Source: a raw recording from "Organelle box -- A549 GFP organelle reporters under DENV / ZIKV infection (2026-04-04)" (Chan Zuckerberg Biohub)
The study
Live human A549 lung adenocarcinoma cells, each well carrying one GFP-tagged organelle marker, were imaged in 3D every 6 h on a spinning-disk confocal, either uninfected, Dengue-infected or Zika-infected. The collection allows organelles and cell shape to be compared across conditions. For this marker there are 18 fields per condition, from two wells each; fields of one well may overlap and are not independent replicates.

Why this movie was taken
It is one Dengue field of the GOLGA2 set, not chosen for what it shows. Left: GFP-GOLGA2 (Golgi apparatus), archive maximum projection, possibly not spanning the whole cell depth, reduced in size, gamma 0.7, fixed contrast; the brightest parts can saturate. Right: label-free phase, one plane, reconstructed from brightfield. 0.352 µm per pixel. Five frames at 0, 6, 12, 18 and 24 h after the first; filming began a few hours after virus was added (exact delay and dose not given). No channel shows which cells are infected. Bleaching, drift and focus are uncorrected. Cells can move, divide or detach unseen between frames. Virtual-stain channels are not shown.

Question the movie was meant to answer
Do the Golgi marker's brightness and arrangement, and the cells' number and shape, change over 24 h in a Dengue-exposed well, and how does this compare with uninfected and Zika wells?

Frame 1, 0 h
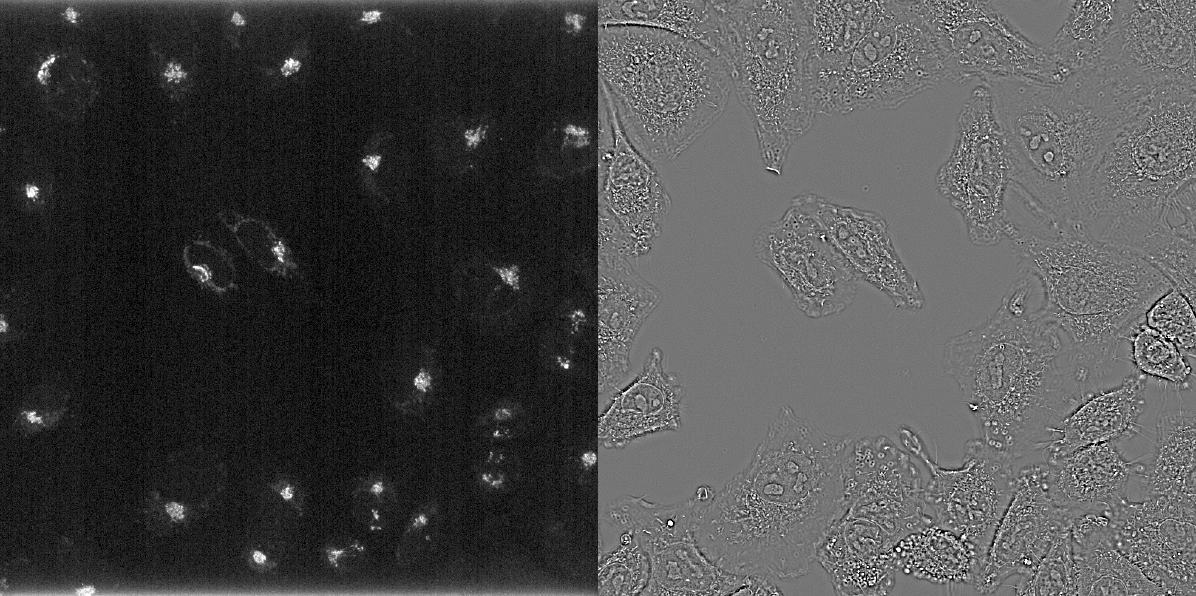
These A549 epithelial cells carry GFP-GOLGA2 (GM130), a matrix protein on the cis face of the Golgi that helps tether vesicles arriving from the ER and supports the linking of stacks into a ribbon. In interphase, dynein pulls Golgi membranes along microtubules toward the centrosome, so the ribbon normally sits compactly beside the nucleus; in mitosis it disperses and then reassembles. Dengue replicates on remodelled ER membranes, and new virions bud into the ER and mature through the Golgi. The experiment therefore asks whether exposure alters this organelle or the cells.

At this first time point, a few hours after virus addition, most cells hold one compact, lumpy juxtanuclear Golgi, the usual interphase arrangement. Toward the lower right, two small adjoining cells share a row of four clusters, about two each, and a compact, sharply outlined pair at the field's edge holds small loose patches in each cell. Both fit new sisters rebuilding their Golgi, although no division was seen. Similar pairs occur in uninfected fields.

The isolated central pair shows, besides a Golgi cluster, the clearest faint GOLGA2 rim around a nucleus-sized oval; a few other cells have weaker rims, as do uninfected cells. The rims could be marker in the nuclear envelope and adjoining ER, or thin Golgi elements. Phase shows mostly flat cells with clear nucleoli around an open gap, and one cell at the lower margin packed with refractile granules, an early sign of stress or simply a granule-rich cell. Nothing identifies infected cells, so this is a starting state.

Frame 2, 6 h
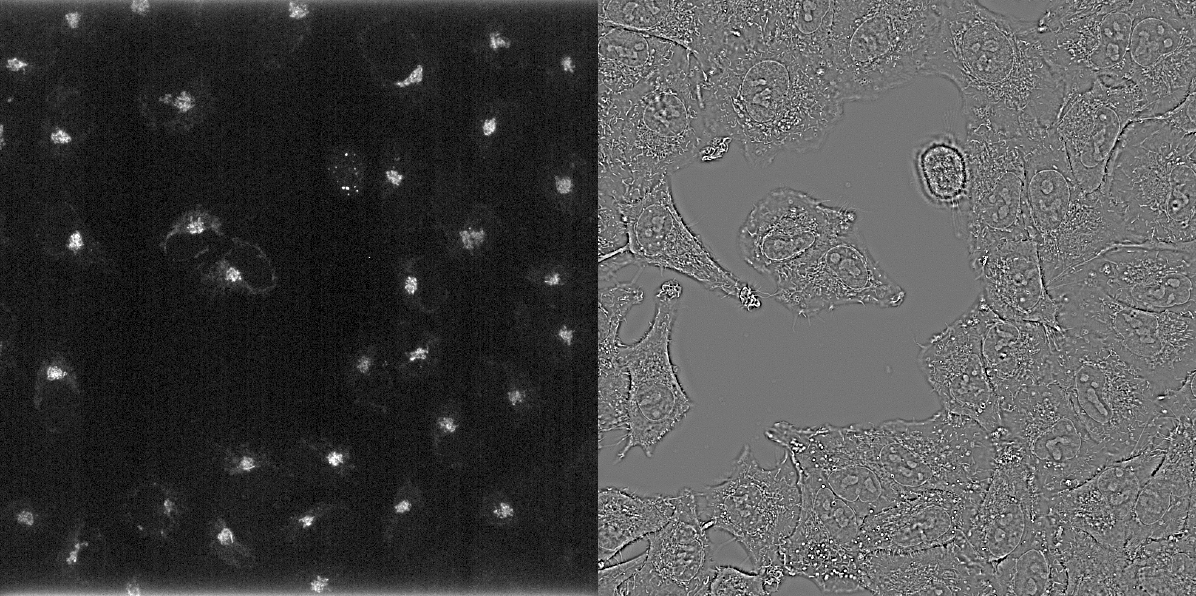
The cells are still cycling and moving, and their interphase Golgi stays compact, so this interval shows no general Golgi breakdown; nearly every cluster is a single piece. One cell at the upper right of the gap has rounded up, and its GOLGA2 is now scattered puncta in a faint haze. That fits mitosis, when in other cells CDK1 phosphorylates GM130, p115-dependent tethering weakens and the Golgi disperses (PMC8581157). A rounded cell in an uninfected field looks the same. Chromosomes are not resolved, so rounding from stress or death remains possible.

The row of four clusters at the lower right is no longer evident, and cells there now carry single clusters, as expected if new sisters have finished gathering their Golgi, although they cannot be tracked across 6 h.

The central pair has spread by nearly a fifth and keeps its nuclear GOLGA2 rims, so these persist rather than being momentary. The open gap has shrunk by about a third as the sheet beside it becomes more continuous, while cells on the opposite margin extend tapered processes. None of this requires infection.

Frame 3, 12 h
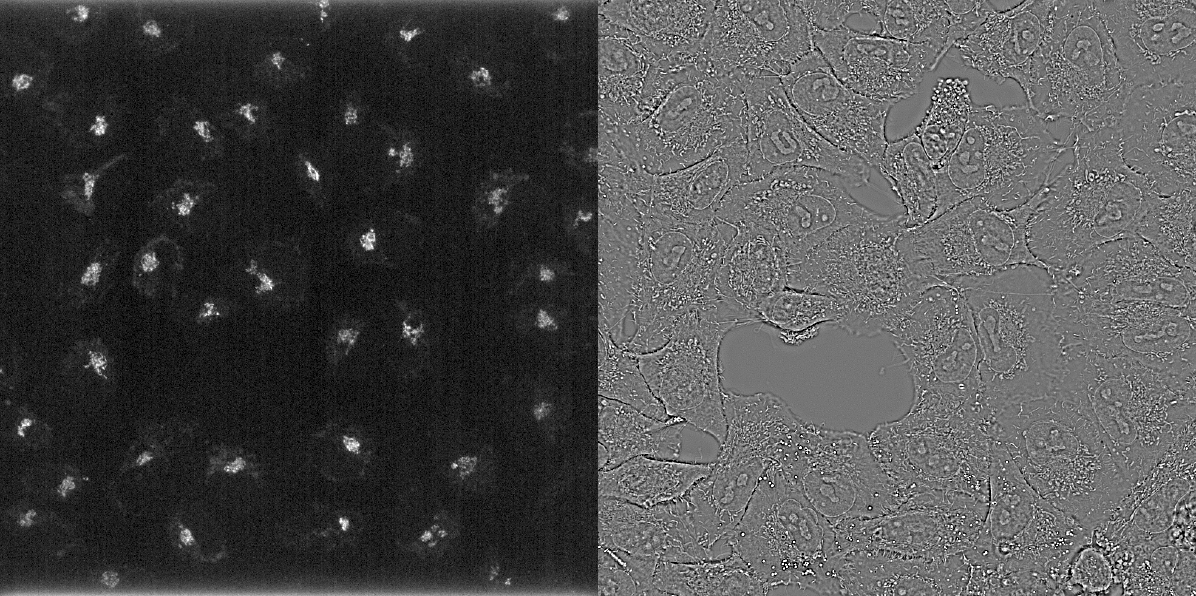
The cells have filled most of the open space, as a healthy epithelial sheet does by spreading, migrating and dividing. Only a smaller pocket remains below the field's centre, with a few slits elsewhere, and more Golgi clusters now lie where the gap was. Which process contributed most cannot be read across 6 h, and stage drift could shift some cells in or out of view.

The rounded cell with scattered GOLGA2 is gone from the gap edge, and cells near there carry juxtanuclear clusters. Division followed by Golgi reassembly would explain this, but its daughters cannot be identified and detachment is possible. Another rounded cell sits at the lower right edge beside strongly granular or blebbed cytoplasm; its GOLGA2 forms loose patches rather than scattered puncta, so contraction is as likely as mitosis. Near the top, a narrow cell is packed with refractile globules yet keeps one Golgi cluster, so its altered cytoplasm is not matched by Golgi fragmentation.

Most Golgi remain single and juxtanuclear. About a quarter lie in two or more pieces, more than at 6 h, but uninfected fields show a comparable loosening at this time, so cell reshaping suffices and early infection is neither shown nor excluded. The isolated pair is no longer separable from the sheet; a cell near its former place keeps a faint perinuclear GOLGA2 rim, but may not be the same one.

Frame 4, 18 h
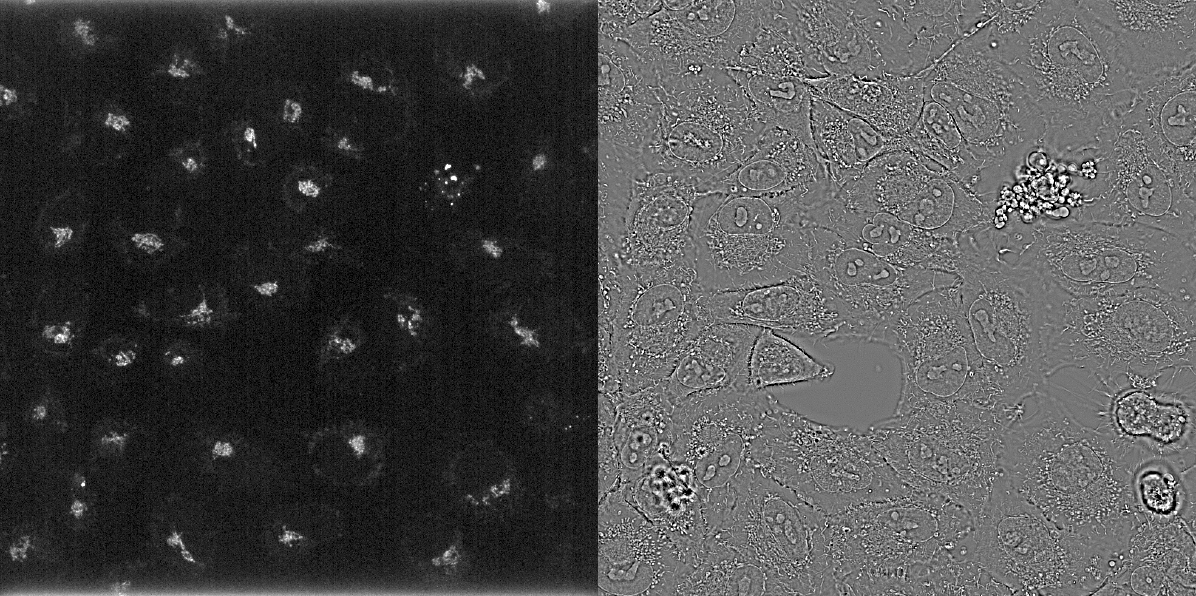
The Golgi has begun to loosen across the attached sheet, and at least one cell has probably died by apoptosis. Most Golgi remain juxtanuclear, but about half are now split into two or more pieces and the typical cluster is wider, its membrane filling less of its outline. Uninfected fields stay compact at this time, while two other Dengue fields, one from another well, and a Zika field loosen too. That fits weakened ribbon linking or altered ER-to-Golgi traffic during infection; dengue and Zika disperse GM130 in other cells (PMC8648732).

At the upper right, a cell has broken into a cluster of rounded blebs, and its GOLGA2 sits in separate bright puncta rather than a ribbon. In other cells, apoptotic caspases cleave Golgi tethers and stacking proteins, which would produce such fragments. A second blebbed cluster at the lower left has little GOLGA2 of its own and may be debris resting on the sheet. Dengue is a plausible cause, but no channel shows whether these cells were infected.

At the right edge, a two-lobed rounded cell with thin retraction fibres and only faint, dispersed GOLGA2 fits late division. The small rounded cell beside it, without clear signal, could be mitotic or dying.

The sheet continues to close the pocket, with a thick triangular cell pointing into it. Faint perinuclear rims are seen in several cells and in uninfected ones, so they are not a sign of infection.

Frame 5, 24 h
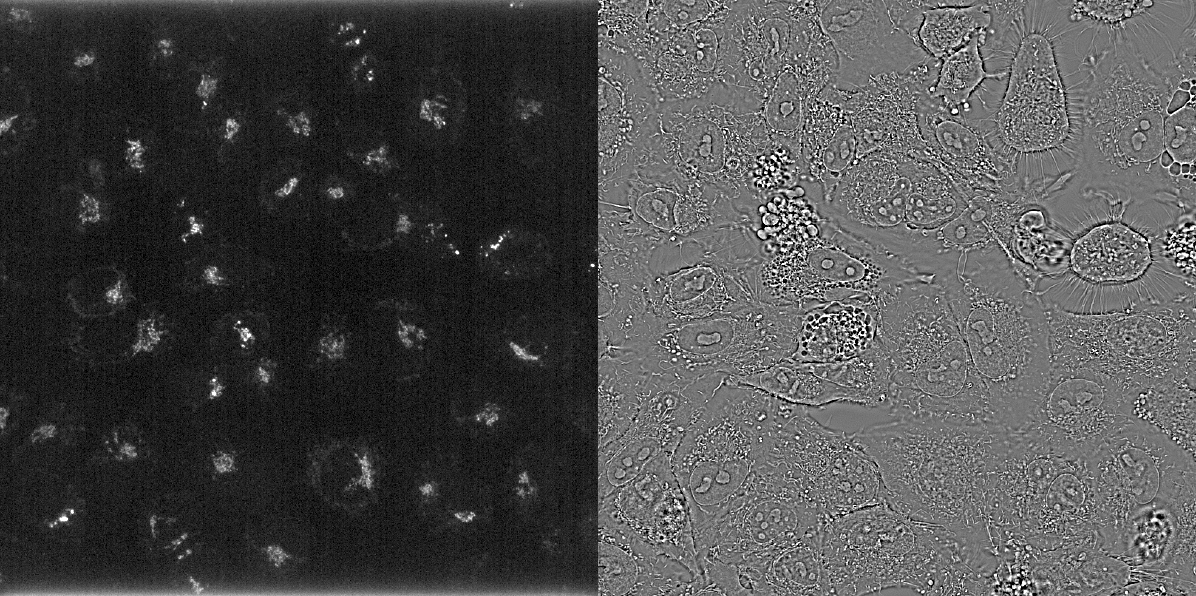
Cell injury has become more widespread, while much of the sheet survives. New blebbed or heavily vacuolated cells lie left of centre, a cell at the right edge is ringed by large clear vacuoles, and several cells nearby have pulled in their edges. Many damaged cells carry GOLGA2 as bright, separate fragments, consistent with the ribbon collapsing during stress or apoptosis. Vacuoles of this kind can come from swollen ER in Zika-infected cells (PMC6971992), but their origin is not marked here.

Two contracted cells are fringed with retraction fibres. The tapered one keeps one loosened Golgi group; the oval one has a row of bright fragments and a faint cell-wide haze. Injury could cause this, but so could entry into mitosis, since rounding uninfected cells show the same fringe.

Elsewhere, most Golgi remain juxtanuclear, and about half are split into two or more pieces, much as at 18 h; uninfected fields stay near a fifth. Around one large nucleus in the lower centre, probably the same cell, a compact cluster has become an elongated band while the faint rim persists. Reduced ribbon linking or altered ER-to-Golgi traffic could contribute, as could cell reshaping.

The pocket has nearly closed, and the likely dividing cell is no longer recognisable. Similar blebbed and vacuolated cells appear at this time in other Dengue fields and a Zika field, but not in two uninfected fields, so infection is the likely cause of the damage.

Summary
GOLGA2 (GM130) marks the cis-Golgi, which interphase cells gather beside the nucleus along microtubules. At 0 h, these Dengue-exposed A549 cells mostly had one compact cluster each and surrounded an open gap, with two pairs probably rebuilding their Golgi after division. By 6 h one cell at the gap had rounded and scattered its GOLGA2, probably in mitosis. The sheet filled most of the gap by 12 h and nearly all of it by 24 h through some mix of spreading, migration and division. Golgi clusters rose from just under 30 to about 40, though clusters are not an exact cell count. Among cells without obvious damage, Golgi split into two or more pieces rose from about 6% at 6 h to a quarter at 12 h and half at 18 and 24 h. A few granular cells were present earlier; a blebbed cell with GOLGA2 in bright puncta, probably apoptotic, appeared at 18 h. By 24 h blebbed, vacuolated or retracted cells were more common, and many carried fragmented Golgi. The system thus moved from a growing epithelium to one still largely attached but increasingly damaged.

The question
Yes for arrangement and shape, and infection is the likely reason. Two uninfected fields (one per well) kept compact Golgi through 24 h, about a fifth in two or more pieces, and showed no blebbed or vacuolated cells. Two other Dengue fields (one from the second well) and one Zika field loosened and developed damaged cells as this field did; the Zika field loosened at least as much. Golgi number rose in all six fields, so growth was not visibly stopped. Golgi grew dimmer on average by about 30% here and 20% in uninfected fields, but total signal per cluster fell by about a third in both, so no Dengue-specific loss of GOLGA2 is shown; bleaching, focus and saturation limit this. Six fields from five wells, unmarked infection and unequal crowding limit the comparison.

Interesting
1. Faint perinuclear GOLGA2 rims recur from 0 to 24 h, clearest in the early pair and a large lower-central cell, and also occur in uninfected cells, so they are not an infection effect. They could be marker in the nuclear envelope and ER, perhaps from overexpression, or thin Golgi elements. Co-staining endogenous GM130, lamin and an ER marker would test this.

2. Golgi loosening reaches well beyond visibly injured cells: by 18 h it affects half the intact cells, when only one or two were blebbed. It may be an early response to infection, as other flavivirus work suggests (PMC8648732), rather than a product of death; confidence is moderate. Tracking single cells every few minutes with viral and caspase markers would show which comes first.

3. Damaged cells at 24 h lie in groups, left of centre and at the upper right, beside intact neighbours, though fringed cells in the second group could be entering mitosis. Local viral spread or shared stress could explain this, but one field may show chance grouping; confidence is low. Viral antigen staining and spatial statistics across all conditions would test it.

